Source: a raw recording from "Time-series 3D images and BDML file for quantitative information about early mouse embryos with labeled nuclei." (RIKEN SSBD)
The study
Fifteen ICR mouse embryos with fluorescent histone H2B (eleven H2B-mRFP1, four H2B-mCherry under different imaging conditions) were imaged in 3D every 10 min for about 3.5 days from the pronuclear stage, to develop a method for segmenting nuclei.

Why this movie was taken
It is one of the eleven H2B-mRFP1 recordings, not chosen for any particular event. It shows one living preimplantation embryo (Jcl:MCH(ICR)) in culture; no treatment is recorded. Grey is H2B-mRFP1, marking chromatin: nuclei, mitotic chromosomes and polar-body chromatin. Cell outlines are not labelled. Confocal, 20x oil lens; single panel, field 108 x 102 µm, 0.2 µm per pixel after 4x enlargement. There are 11 frames, 8 h 20 min apart, from 0 h to 83 h 20 min after imaging began (times inferred from file numbers; time since fertilisation unknown). Only every 50th time point is present, so whole divisions can fall between frames and single nuclei cannot be reliably followed. Each frame is a lightly smoothed maximum projection of 51 planes 1.75 µm apart, so nuclei at different depths can overlap. Contrast is fixed (gamma 0.55, brightest spots clipped), without bleaching or drift correction.

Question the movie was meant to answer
How do the number, size, shape, brightness and arrangement of labelled nuclei in the embryo compare from one time point to the next?

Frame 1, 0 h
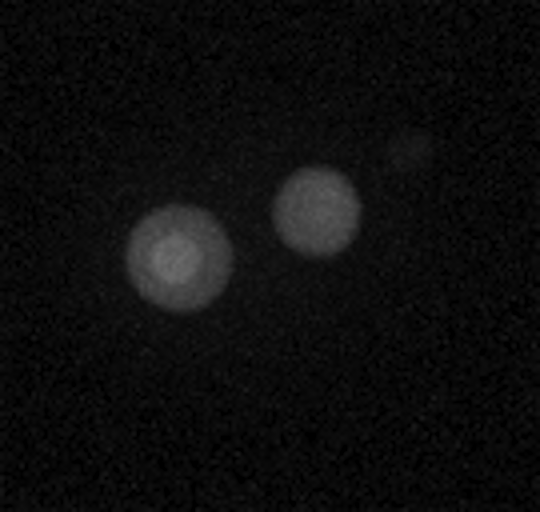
This is a mouse zygote at the pronuclear stage, in which the sperm and egg genomes still sit in separate nuclei in one cytoplasm. Normally each pronucleus replicates its DNA while the two move together. Their envelopes then break down, and the chromosomes meet on the first mitotic spindle. Cleavage divisions follow without overall growth, so cells and usually nuclei become smaller as the embryo proceeds towards a blastocyst. H2B-mRFP1 enters chromatin, so the recording can report nuclear number, size and condensation, though not cell boundaries.

The zygote appears to be in interphase: two smooth, round nuclei, about 21 and 18 µm across, lie apart with diffuse H2B and no condensed chromosomes. Their large, unequal sizes fit pronuclei better than sister nuclei of a two-cell embryo. The larger is probably paternal, as is typical in mouse, and the smaller maternal, but H2B cannot prove parentage. The faint patch beyond the smaller one is probably a polar body, which would fit that assignment.

The larger pronucleus has a bright core about 10 µm wide. A core of this size also marks the larger pronucleus in three other embryos of the set, so it is probably H2B concentrated inside the pronucleus rather than a polar body at another depth. It may be reporter gathered in or around the large nucleolar precursor; in cultured human cells, overexpressed H2B can accumulate in nucleoli (PMC6165600). The modest overall signal may mean that the reporter is still accumulating.

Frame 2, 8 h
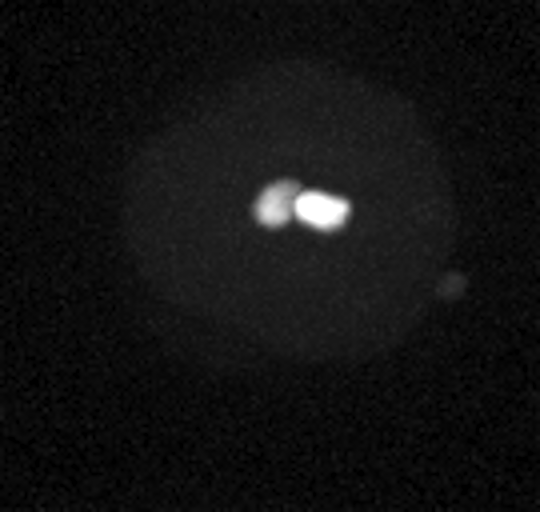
The zygote is most likely in its first mitosis. The two large, diffuse nuclei are gone, and near the cell centre lie two compact, smooth-edged H2B masses, about 13 by 9 µm and 12 by 8 µm. H2B now also faintly fills a cytoplasm roughly 65 µm wide, as expected if the pronuclear envelopes have broken down and released unbound H2B. No second cell is resolved, but a dimmer crescent along one side of this haze could be part of a second lobe at another depth, so cytokinesis may have begun.

The masses touch end to end but remain distinct. They lack projecting arms; in another embryo of this set, prometaphase chromosomes at 8 h spread over about 24 µm. This one is therefore probably past prometaphase. The masses may be the maternal and paternal chromosomes side by side at metaphase: in mouse zygotes each set builds its own spindle before the two align (PMC8563290). Alternatively, they are sister sets in anaphase or telophase on a spindle tilted in depth, with the dimmer set deeper. One frame cannot decide.

Condensation concentrates the signal, and further reporter accumulation probably adds to it. The faint body at the cell margin is probably a polar body; the dimmer central mass is far brighter than it, so that mass is unlikely to be one too. The body's new position could reflect rotation.

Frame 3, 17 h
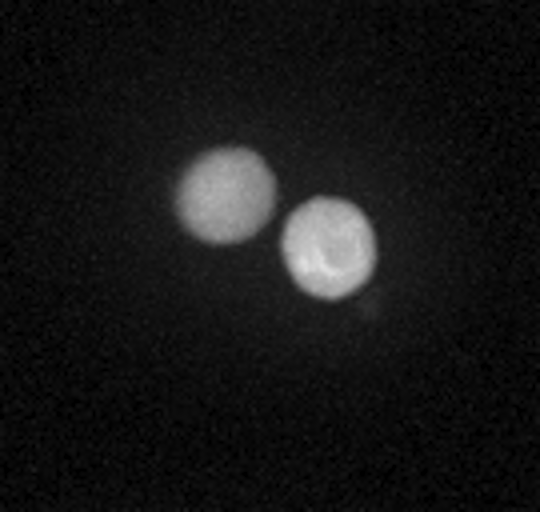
The embryo has most likely completed its first cleavage and is now a two-cell embryo in interphase. The condensed masses have been replaced by two round nuclei of nearly equal size, about 20 µm across, with H2B spread through decondensed chromatin. The hazy cytoplasmic outline has faded, as expected if rebuilt envelopes import unbound H2B back into nuclei. Without cell outlines, a binucleate cell after failed cytokinesis cannot be excluded.

The dimmer, softer nucleus probably lies deeper; the cleavage axis would then be tilted, making the nuclei look closer together than they are. The sharper nucleus has a dim round area about 7 µm wide, partly bordered by brighter H2B. This is probably a nucleolar precursor with chromatin around it, since an overlapping body could not darken a maximum projection. A very faint patch just beside this nucleus is probably the polar body.

In mouse, this long cell cycle includes major zygotic genome activation, which H2B cannot report directly.

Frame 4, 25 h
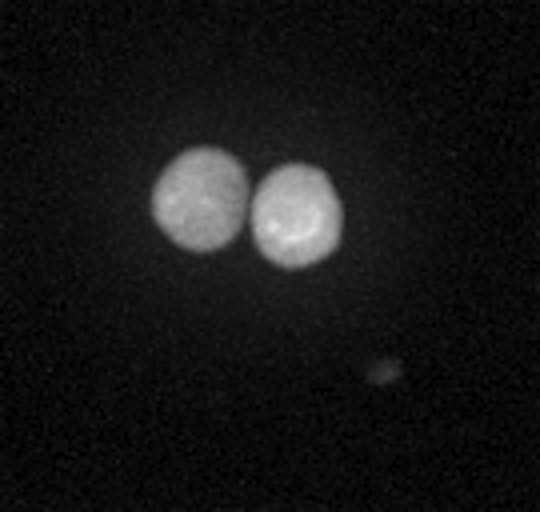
The embryo remains in interphase at the probable two-cell stage. There are still two nuclei, each about 18–22 µm across with diffuse H2B, and neither has condensed mitotic chromosomes. In mouse, the second cell cycle has a long G2 and often lasts most of a day, so G2 is likely some 17 h after the probable first mitosis. H2B cannot confirm it.

The brighter nucleus keeps a curved H2B-rich band with a compact spot beside it, so the pattern has lasted across both frames, as expected of chromatin around a nucleolar precursor. The dimmer nucleus now shows small bright foci, possibly chromocentres, although sharper focus could also reveal them. The nuclei lie closer in projection, perhaps through embryo rotation or nuclear movement; a binucleate cell remains possible.

The faint separate body, about 5–7 µm across, is probably the polar body, now farther from the nuclei in projection than the faint patch at 17 h. Rotation of the embryo or of the body around it could explain that shift.

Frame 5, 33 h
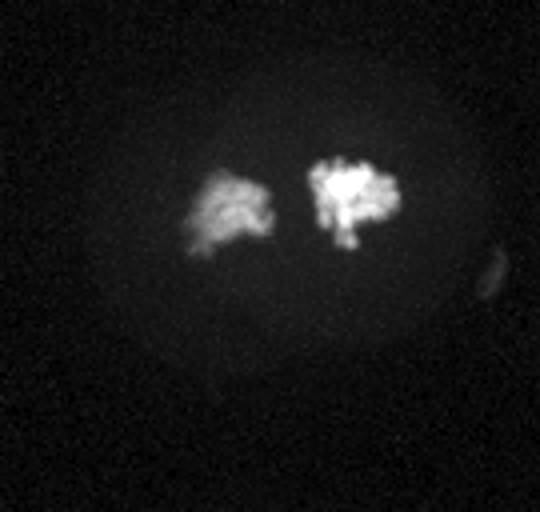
Both nuclei have entered mitosis, most likely the second cleavage division. The smooth nuclei have become two ragged H2B masses, each about 18 µm across including projecting chromosome arms, and the brighter one is partly clipped. The irregular outlines suggest prometaphase, as spindle microtubules capture and gather chromosomes; a metaphase plate seen face-on or tilted is possible. Neither mass has visibly split into anaphase sets.

Faint H2B again fills the cytoplasm, as expected after envelope breakdown, across a region nearly 80 µm wide. Its hint of two overlapping lobes and the separate chromosome sets favour two blastomeres over a binucleate cell, without proving it. Both are in mitosis together, so their cycles remain closely matched. Mitosis comes about 25 h after the first, supporting the G2 reading at 25 h.

The dimmer, blurrier set probably lies deeper. The faint body at the cytoplasm's edge, now elongated, is probably the polar body, displaced perhaps by embryo rotation.

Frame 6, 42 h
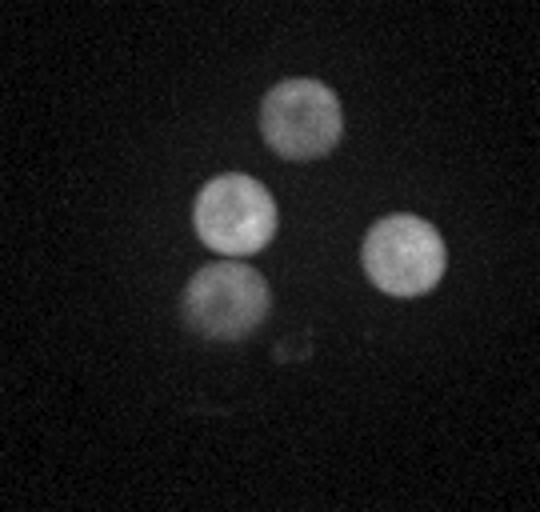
The embryo has most likely completed its second cleavage and is now a four-cell embryo in interphase. Both chromosome sets seen in mitosis at 33 h have separated, leaving four smooth, round nuclei with decondensed chromatin. No stray H2B fragments or micronuclei are visible beside them, so there is no sign of gross missegregation. The cytoplasmic haze has faded again, fitting renewed nuclear import of unbound H2B.

The nuclei are all about 17 µm across, against roughly 20 µm at the two-cell stage. This fits cleavage without growth, since nuclear size tends to follow the shrinking cytoplasm. Dim patches within them are probably nucleolar precursors. All four are in interphase, so no large asynchrony is evident.

Two nuclei are dimmer, the lowest also blurred, probably because they lie deeper; the four blastomeres may form a tetrahedron. Sister pairs cannot be assigned. The faint ring-like body, about 8 µm wide, is probably a polar body; the faint streak beyond it may be another.

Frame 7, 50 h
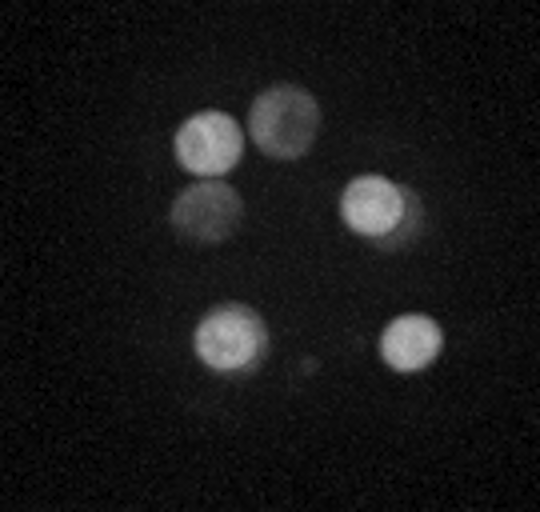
The embryo has most likely completed its third cleavage and is now an eight-cell embryo in interphase. Seven nuclei are distinct, and an off-centre dim rim around one bright nucleus is best explained by an eighth beneath it. None is condensed, so all four blastomeres probably divided within this interval, still loosely in step. With the previous mitosis seen at 33 h, the third cycle took roughly 9–17 h, against about 25 h for the second, as expected once the long two-cell G2 has passed.

The nuclei have shrunk from 17 µm to about 12–14 µm, consistent with continued cleavage without growth. Four are bright and sharp and four dim and blurred, probably because they lie in upper and lower tiers; the reporter itself need not differ.

In mouse, blastomeres compact and polarise at this stage, but H2B shows neither. The faint polar-body candidate is now a spot about 4 µm wide, perhaps condensing or partly out of focus.

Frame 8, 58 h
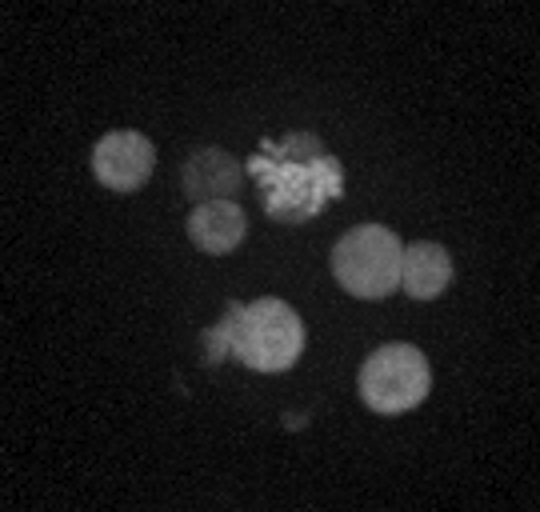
The embryo is moving from eight towards sixteen cells, and its blastomeres are no longer in step. One cell is clearly in mitosis: its bright, tangled chromosomes, with projecting arms, span about 19 µm and suggest prometaphase. The dimmer, ragged mass against another nucleus is probably a second mitotic set, deeper or partly hidden.

The interphase nuclei now fall into two rough sizes. Three are about 14–15 µm, larger than most at 50 h, as if they had grown through interphase and were yet to divide. Four are about 10–13 µm and may be new daughters. Dim patches above and below the bright chromosomes suggest one or two nuclei beneath, giving about 10–11 cells. Eleven would fit three completed divisions, but lineage cannot be followed.

In mouse, this round begins to separate inner from outer cells; the projection cannot show that. Interphase nuclei are generally dimmer, perhaps through bleaching or reporter dilution. A faint polar-body candidate remains.

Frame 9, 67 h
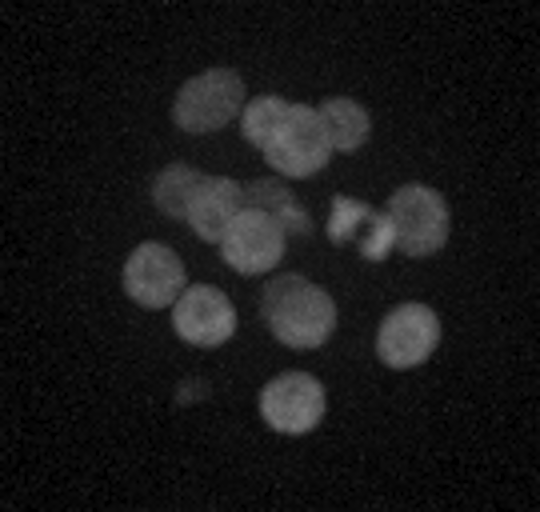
The embryo has probably completed its fourth cleavage, reaching about sixteen cells. About fifteen interphase nuclei can be distinguished, two of them only as dim shapes behind others, and one further cell is dividing. That cell is in anaphase: its chromatids form two compact plates, each about 6–7 µm long and 8.5 µm apart centre to centre, as the spindle pulls the sets toward opposite poles. Faint H2B links across the gap may be trailing chromosome arms or blur.

If the count is right, this division opens the fifth round; two miscounted nuclei would instead make it a late eight-cell blastomere. Either way, cycles remain staggered. A brighter streak on a dim central nucleus could be another, deeper mitotic set, but it is less than half as bright as the anaphase plates and no brighter than a nearby interphase nucleus, so overlap is likelier.

Most nuclei are 12–14 µm, a few nearer 10 µm, so the 14–15 µm class seen at 58 h has largely gone, fitting its division. Both interphase and mitotic chromatin look dimmer, suggesting reporter dilution or bleaching. Inner and outer cells cannot be separated, and no clear blastocoel-like gap is evident. A faint polar-body candidate persists.

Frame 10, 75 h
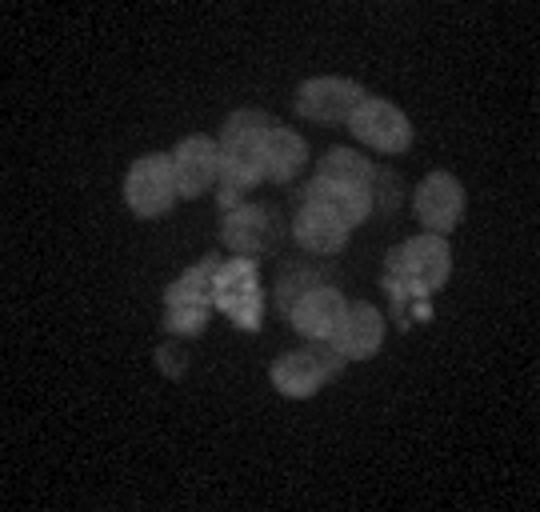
The embryo is partway through its fifth cleavage round, moving from about 16 cells towards 32. About 20–24 nuclei or chromosome sets can now be separated, though overlap makes the count uncertain, which supports the 67 h anaphase as an early division of this round. Two neighbouring cells appear to be entering or in mitosis: one chromatin mass is bright, coarse and angular, the other dimmer and granular. Each is too large and irregular to be an anaphase plate, so prophase or prometaphase is likelier.

Another granular cluster overlaps an interphase nucleus and includes a round, bright spot about 4 µm wide. These could be prometaphase chromosomes or fragments of a dying cell; one frame cannot decide.

Many interphase nuclei are now 10–12 µm, and several at the margin are oval. Outer cells flattening into trophectoderm could produce this shape, but lineage is unlabelled. The nuclei span no wider an area, so no expanded blastocoel is evident. Interphase nuclei have dimmed again, and the polar-body candidate persists.

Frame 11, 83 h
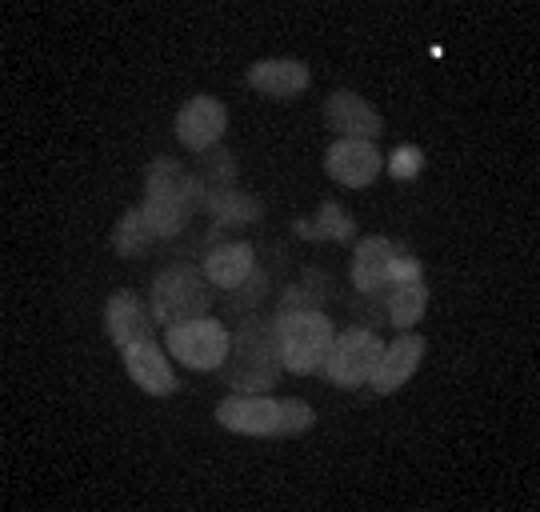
The embryo is probably nearing the end of its fifth cleavage round and may be starting to become a blastocyst. About 25–30 nuclei can be separated, against 20–24 at 75 h, with overlap limiting the count. The coarse, bright chromosome masses are gone, so those cells have probably divided. No mitotic figure is certain, but a bright, bar-like patch about 6 by 4 µm between two marginal nuclei could be a metaphase plate seen edge-on, condensed chromatin in a dying cell, or overlap of its neighbours.

Several nuclei at the margin are now flattened along the embryo's edge, about 12 by 7 µm, which strengthens the case for outer cells stretching into trophectoderm. A nucleus-free gap near one end is about 19 µm across, against 11 µm for the largest gap at 75 h. In mouse, trophectoderm pumps ions and water follows, opening the blastocoel; this gap may be an early cavity, but H2B cannot show fluid. The nuclei span about 76 µm in the longest direction, more than at 75 h (69 µm) but no more than at 67 h, so clear expansion is not shown.

A smooth, bright 7 µm body at the margin is about twice as bright as the brightest interphase nuclei. A pyknotic nucleus is likelier than a polar body, since the earlier polar-body candidate was always dim. An irregular two-lobed mass inside, about 11 by 7 µm, is no brighter than interphase nuclei, so it is more probably a misshapen or overlapped nucleus than condensed chromosomes, unless it lies deep. Interphase nuclei remain dim, and the earlier polar-body candidate cannot be identified with confidence.

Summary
Early mouse development divides one large cell into many without overall growth, then sorts them into outer trophectoderm and inner cells. H2B-mRFP1 follows the chromatin through this.

At 0 h the zygote held two large interphase pronuclei. It was probably in first mitosis at 8 h, with compact chromosome masses and H2B released into the cytoplasm. Two interphase nuclei were present at 17 and 25 h, fitting the long two-cell cycle. Both entered mitosis at 33 h and gave four nuclei by 42 h.

About eight nuclei were present by 50 h. Cycles were staggered by 58 h, when mitotic and interphase cells coexisted. The embryo reached about 16 cells at 67 h, with one in anaphase, and 20–24 at 75 h. At 83 h about 25–30 nuclei partly surrounded a nucleus-free gap near one end, and flattened nuclei lined the margin. This suggests early trophectoderm and perhaps a blastocoel, though cell outlines, fluid and fate markers were not imaged.

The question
The movie answers partly. Nuclear number is clear to 42 h apart from the mitotic 8 h frame (two pronuclei, two nuclei, then four), nearly clear at 50 h (about eight), and approximate from 58 h because nuclei overlap. Nuclear diameter fell from 18–21 µm (0 h) to about 17 µm (42 h), 12–14 µm (50 and 67 h) and often 10–12 µm (75 h). Shape stayed round in interphase until oval and flattened nuclei appeared at the margin at 75 and 83 h. Chromosomes condensed at 8, 33, 58, 67 and probably 75 h. The brightness of interphase nuclei rose from 0 to 25 h, and that of the brightest fell about four- to fivefold from 50 to 75 h; depth, bleaching and projection prevent reading it as H2B amount. The nuclei spanned about 76 µm at 67 h, 69 µm at 75 h and 76 µm at 83 h, while the largest gap between them widened from about 11 µm at 75 h to 19 µm at 83 h. Arrangement in depth is lost.

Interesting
1. Asynchrony first became visible between 50 and 58 h, but it may have begun earlier. In fertilised mouse embryos studied elsewhere, the three-cell stage lasted a median of 1.0 h and the five- to seven-cell stage 1.7 h (PMC3329427), so frames 8 h 20 min apart would usually miss such offsets. Two other embryos of this set were caught out of step earlier: one with three nuclei at 33 h, another with one of its four cells in late division at 42 h. Blastomeres may acquire different cycle lengths, or small early offsets may accumulate. I am confident of the asynchrony, not of its onset or cause. Tracking every lineage in the full 10-min series would separate these.

2. Nuclei stayed near 12–14 µm from 50 to 67 h while their number roughly doubled, so total nuclear volume probably rose. Without cytoplasmic growth, the nuclear share of each cell would increase. Confidence is moderate, because 50 h nuclei may have been newly formed and still expanding. Segmented 3D volumes, matched for time since mitosis and paired with a membrane marker, would test it.

3. At 83 h a smooth 7 µm body at the margin was about twice as bright as the brightest interphase nuclei, and a smaller bright, bar-like patch lay between two other marginal nuclei. The first could mean cell death as lineages form, as the earlier polar-body candidate was always dim; the second could be a metaphase plate, dying chromatin or overlap. Confidence is low. Tracing them back through the full stacks, then staining for cleaved caspase-3 and TUNEL in similar embryos, would help.

